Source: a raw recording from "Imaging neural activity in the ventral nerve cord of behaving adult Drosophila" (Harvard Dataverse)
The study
The authors open the dorsal thorax of adult flies to image nerve cord neurons by two-photon microscopy while the tethered animal can walk or groom on an air-supported ball.

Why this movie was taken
It is one whole trial of many, collected to assess the functional properties of the DNa01 descending neuron pair; it was not chosen for its content. Adult female, DNa01 split-Gal4 (SS00731) > GCaMP6s, tdTomato. Left: x-z cross-section of the neck connective, cutting axons end-on. Cyan, GCaMP6s (calcium); red, tdTomato (activity-independent); white, both. Cyan rising relative to red reports calcium; shared shifts or changes suggest tissue motion, which is not corrected. Spots are not individually identified and may include other axons; the fly's left/right is unrecorded. Horizontal scale 0.104 µm/px; vertical is depth, scale unknown, with optical elongation. Each image averages 2 scans, smoothed, at fixed contrast. Right: simultaneous infrared side view, one snapshot per frame, so steps and walking direction are not resolved; yellow is a computed tint on pixels that moved during that frame. Black means no video (available 0.7-235.5 s). 325 frames, 0.727 s apart, 0-235.5 s. No air puff was detected; there is no control group.

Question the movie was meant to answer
Does the calcium signal in the labelled axons change over the trial, and does any change relate to the fly's movements?

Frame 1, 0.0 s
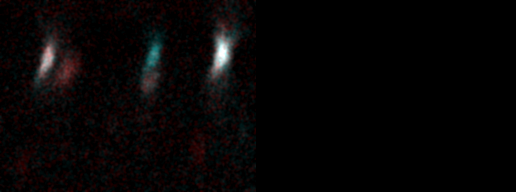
The DNa01 descending neurons link the fly's brain to its leg motor circuits. Each of the pair has its soma and dendrites in the brain and sends an axon through the neck connective into the ventral nerve cord, where it contacts premotor and motor networks. Other work associates DNa01 with walking and especially steering, with the two sides' activity differing as the fly turns. Spikes arriving in these axons open voltage-gated calcium channels, and GCaMP6s brightens as it binds calcium, decaying over a second or more, so it reports bouts of firing rather than single spikes. The trial asks whether that calcium rises with particular movements.

Here the connective holds several labelled profiles. Two strong ones lie far apart and might be the DNa01 pair, though nothing identifies them. One has roughly matched GCaMP6s and tdTomato; the other is brightest in both, near the top of the display range. A dimmer, tdTomato-dominated profile adjoins the first, and a middle profile is GCaMP6s-rich in its upper part. These differences may reflect expression level or resting calcium as much as firing, so one frame sets only a baseline. Behaviour is unknown, because the video has not yet begun.

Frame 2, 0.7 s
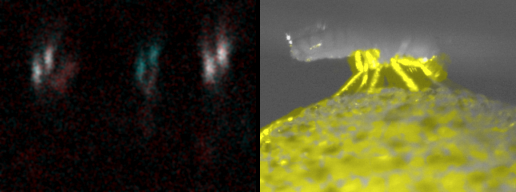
The fly is active on the ball. Movement is flagged in its legs and across much of the ball's surface, which fits legs driving the ball, probably walking, though a single snapshot cannot show gait or direction.

The neck connective is moving too. Each main profile now appears double, with a similar offset at all three sites and in both GCaMP6s and tdTomato. New axons could not appear in under a second, so the same axons were most likely caught at two positions in the two averaged scans. Muscle contraction or strain on the body probably shifted the connective.

The brightest profile has dimmed in both markers, as expected when its light is split between two positions. It also looks less GCaMP6s-rich, but it began near the display limit, so this is weak evidence for falling calcium. The middle profile remains GCaMP6s-rich, and no axon shows a clear calcium rise with this movement.

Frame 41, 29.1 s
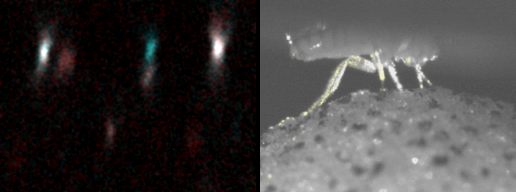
The fly has gone from sustained leg activity, probably walking, to standing almost still, and calcium in the two outer axons appears to have varied with this. Legs and ball keep moving until about 28.4 s; by 29.1 s only slight leg movement is flagged.

During activity, the outer axon beside the tdTomato-dominated profile becomes GCaMP6s-rich by about 5 s and stays so. Its far counterpart remains tdTomato-leaning at 5.8 and 14.5 s, then becomes clearly GCaMP6s-rich at 19.6 s. In the first still moment both are closer to balanced, probably the beginning of a decay rather than a resting level. Motion alone should not change one axon's marker ratio in this way, so firing probably rose and then eased, at times unequally between the two. Unequal drive would suit steering, but turns cannot be read here and saturated cores blur the ratio.

The middle profile stays GCaMP6s-rich throughout, more like expression or steady calcium. A faint deeper profile comes and goes from the first seconds in both markers, as at 13.1 s, and is clearest at the stop, probably through tissue shift. The profiles are single at rest, fitting movement-driven displacement, although some active moments are single too.

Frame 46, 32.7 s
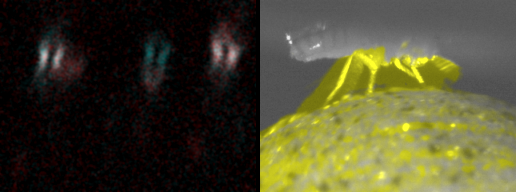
The DNa01 candidate axons lose calcium while the fly stands still and regain it as leg activity restarts. Over the quiet 1.5 s to 30.5 s, both outer axons drift from near balance to tdTomato-leaning, while the middle profile keeps its GCaMP6s-rich top. That fits firing having stopped and GCaMP6s shedding calcium.

The legs and ball are moving by 31.3 s, when both axons still lean toward tdTomato. They whiten at 32.0 s, and by 32.7 s the one beside the tdTomato-dominated profile is about balanced, its counterpart slightly less so. Calcium thus becomes visible about one frame after movement, but indicator lag means firing could have begun with it or before it.

Doubling of all three main profiles returns with vigorous movement, supporting connective displacement between scans. The deeper profile fades in both markers, probably leaving the imaged plane.

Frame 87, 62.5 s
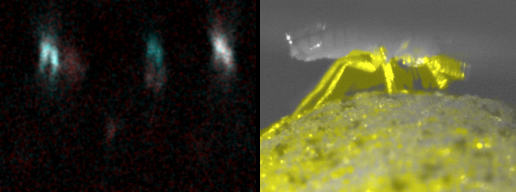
The DNa01 candidate axons go through two more stops and restarts, and between them their calcium is clearly unequal during movement. At 37.8-38.5 s the legs and ball are still and both outer axons lean toward tdTomato, while the middle profile keeps its GCaMP6s-rich top.

Recovery is one-sided. The axon beside the tdTomato-dominated profile whitens within about a second of the restart at 39.3 s, but its counterpart stays tdTomato-leaning through some 3 s of leg and ball motion and approaches balance only around 43 s. The inequality reverses at 46.5 s, when the first axon dips while its counterpart is balanced. Such opposite differences during movement would suit steering drive, though turns remain unreadable.

A second stop at 49.4-50.9 s brings both axons down again. They are still low at 52.3 s despite vigorous motion because movement restarted only at 51.6 s and the indicator lags; by 53.8 s both are near balance or above. Both are GCaMP6s-rich at 57.4 s, and by 62.5 s the first remains so while its counterpart is nearly balanced.

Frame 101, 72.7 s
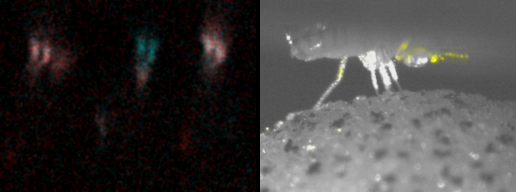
The DNa01 candidate axons stay calcium-rich through most of a bout of probable walking, then lose that signal as the fly stops driving the ball. At 64.0 s movement is slight but both axons remain bright in GCaMP6s. The far counterpart then dips toward tdTomato at 64.7-65.4 s, perhaps because its firing eased in the lull, and returns to near balance by 66.1 s; the axon beside the tdTomato-dominated profile stays GCaMP6s-rich throughout, so the two are again driven unequally.

By 71.2 s the first axon is already less GCaMP6s-rich although the ball still moves, while its counterpart holds until 72.0 s, so firing probably eased in the first before the stop. At 72.7 s both lean toward tdTomato, while the middle profile keeps its GCaMP6s-rich top. The ball and standing legs are now still, but movement persists around the head and in what appears to be a raised foreleg, perhaps grooming. These neurons may therefore follow walking rather than any leg movement. Profiles are doubled here too, so connective displacement does not require vigorous walking.

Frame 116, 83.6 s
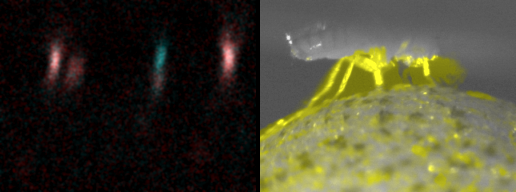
The DNa01 candidate axons complete their calcium decline while the fly stands, then begin to refill as it moves again, the clearest repeat of this cycle so far. The foreleg comes down by 74.1 s while GCaMP6s keeps falling relative to tdTomato, so the raised-leg movement brought no visible recruitment, although lingering decay could hide a weak response. The ratio falls with a time constant of roughly 2-3 s, as expected for this slow indicator after firing stops, and flattens by about 79 s with both axons strongly tdTomato-dominated, probably near their resting calcium.

Slight movement across the legs at 81.4 s leaves both axons low. Vigorous leg and ball motion, probably walking, returns at 82.2 s, and the axon beside the tdTomato-dominated profile starts to whiten there and then; its counterpart is still strongly tdTomato-dominated at 82.9 s and catches up only at 83.6 s. Drive thus probably reached the two axons unequally at this restart. The middle profile keeps its GCaMP6s-rich top and all main profiles are single by 83.6 s, so tissue displacement is an unlikely cause. Whether firing led the movement remains unresolved.

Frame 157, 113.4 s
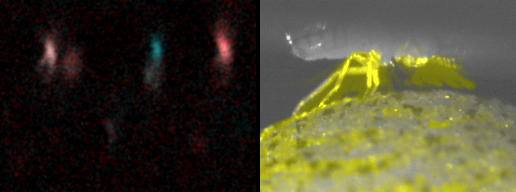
The DNa01 candidate axons refill during a long bout of probable walking, then pass through two short stops, around which they diverge strongly. As movement continues from the last restart, the axon beside the tdTomato-dominated profile becomes GCaMP6s-rich by 85.1 s, about a second before its counterpart recovers. Both then stay high until 99.6 s, with small changes of lead.

The ball slows at 100.3 s and is still at 101.1-101.8 s with the forelegs raised, and both axons lose GCaMP6s. After the restart at 102.5 s the first axon keeps falling until 103.2 s, whereas its counterpart is held higher. By 106-108 s the order has reversed: the first is GCaMP6s-rich and its counterpart clearly tdTomato-leaning, although legs and ball move throughout. That crossing, 3 to 5 s into movement, cannot be decay after a stop shared by both, so the neurons were probably driven unequally; steering is plausible, but turns remain unseen.

A second stop at 109.0-111.2 s takes both down. They are still low at 113.4 s, the counterpart most, because vigorous movement returned only about a second earlier. Displacement should not lower GCaMP6s in one axon alone, and the middle profile stays GCaMP6s-rich.

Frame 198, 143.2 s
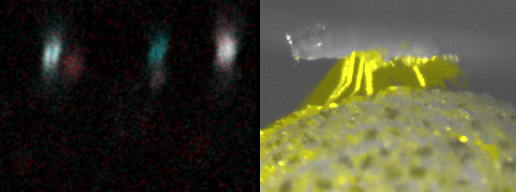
The DNa01 candidate axons recover only partly in a short burst of movement, lose calcium in another stop, then refill through renewed, probable walking. Near 115.6 s the axon beside the tdTomato-dominated profile is near balance and its counterpart lower; the fly then stands from 116.3 to 120.7 s and both decline to a strongly tdTomato-dominated level. During this stop an elongated structure emerges from the abdominal tip. It then hangs down until about 136.7 s and is gone by 138.1 s; it may be an egg or excreta, which the video cannot distinguish. Calcium keeps falling while the abdomen expels it, which fits recruitment tied to locomotion rather than any motor act.

Legs begin to move at 121.4 s and vigorous motion is back at 122.1 s. The far counterpart whitens at once, while the first axon is still strongly tdTomato-dominated and reaches balance only around 124 s, so drive at this restart is probably one-sided. Both are high by 130 s and remain so, consistent with sustained firing. At 143.2 s the first stays GCaMP6s-rich while its counterpart is nearer balance. The doubling and inverted-V shapes shared by all main profiles reflect connective motion during scanning, and the middle profile's GCaMP6s-rich top persists.

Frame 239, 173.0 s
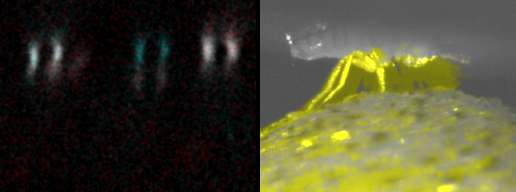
The DNa01 candidate axons swap dominance repeatedly across two stops and restarts, with one axon refilling before the other each time. As the bout ends at 148.3 s, the axon beside the tdTomato-dominated profile is already losing GCaMP6s while the far counterpart holds. The fly stands from 149.0 to 151.9 s and both decline. Movement returns at 152.7 s: the counterpart recovers by 154.1 s, but the first axon is strongly tdTomato-dominated until then and jumps to near balance only at 154.9 s. The low signal at 153.4 s therefore reflects indicator lag after a stop plus late drive to the first axon.

The first then leads until about 160 s while its counterpart falls during motion. After a one-frame pause at 159.9 s they cross again: by 162.8 s the counterpart is near balance and the first strongly tdTomato-leaning, with legs and ball moving. A further stop at 163.6-165.8 s lowers both, and at 167.9 s the first has refilled and its counterpart has not.

Opposite changes in two axons during the same movement point to unequal firing, with steering the likeliest reading, though turns remain unseen. By 173.0 s both have regained GCaMP6s; wide doubling makes the first axon's ratio less reliable, since its second copy probably overlaps the tdTomato-dominated neighbour.

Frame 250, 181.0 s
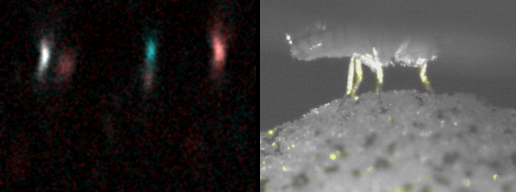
The DNa01 candidate axons are both calcium-rich and then part ways as the fly's bout of probable walking ends. At 175.9 s, with vigorous leg and ball motion, both are GCaMP6s-rich, the far counterpart less strongly in most moments from 173.8 to 177.4 s. By 178.1 s both have slipped back toward balance, although the fly is still moving. At 179.5 s the axon beside the tdTomato-dominated profile is GCaMP6s-rich again, whereas its counterpart leans toward tdTomato.

Firing therefore probably eased in the counterpart first, while the other axon received one more burst of drive. When the ball is still and only slight leg movement remains at 181.0 s, the first holds near balance and its counterpart is strongly tdTomato-dominated. The first axon's remaining signal may be indicator decay rather than ongoing firing. Unequal late drive could reflect a turn before stopping, but the side view cannot show one.

The doubling resolves by the stop and the middle profile keeps its GCaMP6s-rich top, so displacement cannot easily explain one axon's decline.

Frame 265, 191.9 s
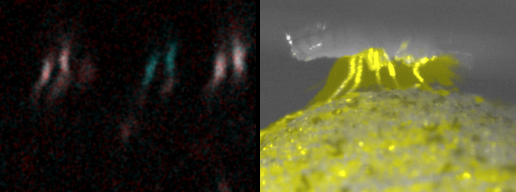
One DNa01 candidate axon, the far counterpart, is partly recruited by a brief burst of movement; both then fall toward rest and begin to refill as the fly starts again. With legs and ball moving at 183.2 s, the counterpart has whitened while the axon beside the tdTomato-dominated profile has lost GCaMP6s since 181.0 s, so the latter's earlier signal was probably decay and this burst did not visibly drive it.

By 186.1 s the ball is still and both axons lean toward tdTomato, although what is probably a foreleg sweeps in front of the head. At 188.3 s that leg is held out almost motionless and both reach a strongly tdTomato-dominated level. Foreleg movement without ball motion again brings no visible rise, supporting a link to locomotion, though decay could hide a weak response.

Vigorous leg and ball motion returns at 189.0 s, and the counterpart again whitens first, within that frame, while the first axon begins to recover a frame later. By 191.9 s both hold partial signal. The profiles are single at 189.7 and 190.4 s and the middle one keeps its GCaMP6s-rich top, so displacement is an unlikely cause.

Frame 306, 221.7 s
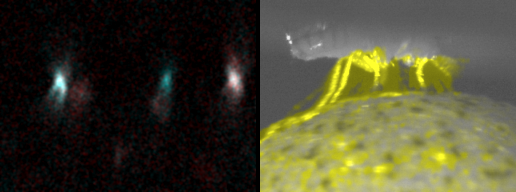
The DNa01 candidate axons rise through a bout of movement, decay in another stop, and refill in opposite order before the one beside the tdTomato-dominated profile comes to dominate. Both are near balance while legs and ball move at 197.0 s, and the first is GCaMP6s-rich by 200.7 s. The fly then stands from about 201.4 to 205.0 s, and both decline together to a strongly tdTomato-dominated level, the signal at 202.1 s being mid-decay.

Movement resumes at 205.7-206.4 s. The counterpart rises at once and is near balance by 207.2 s, whereas the first axon stays strongly tdTomato-dominated until then and recovers over the next 2 s. Since both had fallen to the same level, drive at this restart was probably one-sided.

Both hold only partial signal at 211.5 s. The first then climbs to near balance by 216.6 s and is GCaMP6s-rich by 221.7 s. Its counterpart falls low at 215.1 s, recovers to near balance at 218.1 s, dips again at 220.3 s and ends slightly below balance. The middle profile is steady, so displacement is an unlikely cause. Sustained drive to the first with fluctuating drive to the other would suit turning, which the side view cannot confirm.

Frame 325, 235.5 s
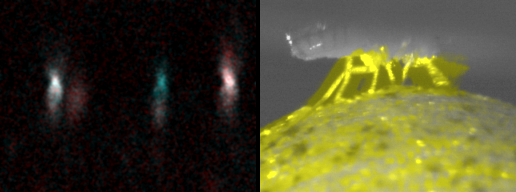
The DNa01 candidate axons go through one last stop and restart, and the trial ends with calcium tied to locomotion but unequal between them. At 223.9 s, with the legs moving, the axon beside the tdTomato-dominated profile is GCaMP6s-rich and its counterpart near balance. With legs and ball almost motionless at 226.1 s both lean toward tdTomato, and by 228.2 s both are strongly tdTomato-dominated, as expected if firing stopped and the indicator decayed over seconds.

Leg and ball motion is back at 229.0 s, and the counterpart again recovers first, over the next 1.5 s. A pause of about one frame at 231.9 s follows, and the counterpart slips back and is low at 233.3 s while the first axon holds; by 235.5 s the first is slightly GCaMP6s-rich and its counterpart only partly recovered. The middle profile keeps its GCaMP6s-rich top.

Across the trial, calcium falls at every sustained stop and returns within a few seconds of movement in at least one axon, but unequally. Steering drive is a plausible reason; without turn measurements or controls, neither that nor causation is shown.

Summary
DNa01 descending neurons carry commands from the brain through the neck connective to leg motor networks; recordings elsewhere show them hyperpolarised when a fly stops and depolarised just before it turns toward their own side [PMC12279373]. GCaMP6s reports firing as calcium that decays over seconds. Two outer profiles are probably the DNa01 pair, though unidentified. Both are near balance or GCaMP6s-rich in most leg and ball movement, probably walking, and become tdTomato-dominated in stops (29.1-30.5, 37.8-38.5, 49.4-50.9, 72.0-81.4, 101.1-101.8, 109.0-111.2, 116.3-120.7, 149.0-151.9, 163.6-165.8, 186.1-188.3, 201.4-205.0 and 225.4-228.2 s). In the longest, the marker ratio decays with a time constant of about 2-3 s.

Refilling is often one-sided at restarts. The axon beside the tdTomato-dominated neighbour leads at 39.3, 82.2 and 166.5 s; its counterpart leads at 122.1, 152.7, 189.0, 205.7 and 229.0 s. They also cross during movement (103-108, 160-163 s). The connective shifts, doubling all main profiles at times, but that should not change one axon's marker ratio.

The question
Partly answered. Calcium changes clearly: GCaMP6s repeatedly rises and falls relative to tdTomato in both outer axons, often with single profiles and a middle profile that does not rise with movement. It relates to movement: both axons fall at every sustained stop, and the ratio follows leg and ball motion with a lag of about 1-1.5 s. Moments when both are low during vigorous motion (52.3, 113.4, 153.4 s) come within about 2.5 s of a stop, so they are mainly indicator lag and late recruitment; more than 4 s after a stop, at least one axon is always recovered. Walking state does not set the balance between the two, which can be strongly one-sided (42.2, 107, 220.3 s). A second trial of this fly shows the same falls and one-sided divergence. Whether firing leads movement, follows turning or causes either cannot be told, given indicator lag, unresolved steps and direction, saturated cores, unidentified axons and no controls.

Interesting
1. After a shared decay, one axon often refills up to about 3 s before the other, and which leads varies. This could be steering drive to one side as walking resumes. I am fairly sure of the divergence, unsure of its meaning. Test: identify each axon's side, measure ball rotation and correlate the calcium difference with turning, then activate or silence one side.

2. Raised-foreleg movement (72.7-74.1, 100.3-101.8, 186.1-188.3 s) and abdominal expulsion (117-121 s) bring no visible calcium rise, so recruitment may be specific to locomotion. Confidence is moderate to low: examples are few, most follow a recent stop, and decay could hide weak responses. Test: evoke grooming from long rest, using a faster indicator.

3. The middle profile keeps a GCaMP6s-rich top through walking and stops. This driver also labels some ascending neurons [PMC12279373], so it may be another axon with steady calcium, or simply one with high GCaMP6s relative to tdTomato. Persistence is clear, cause unknown. Test: trace it to its soma, stain both markers, and image a calcium-insensitive GFP with tdTomato.

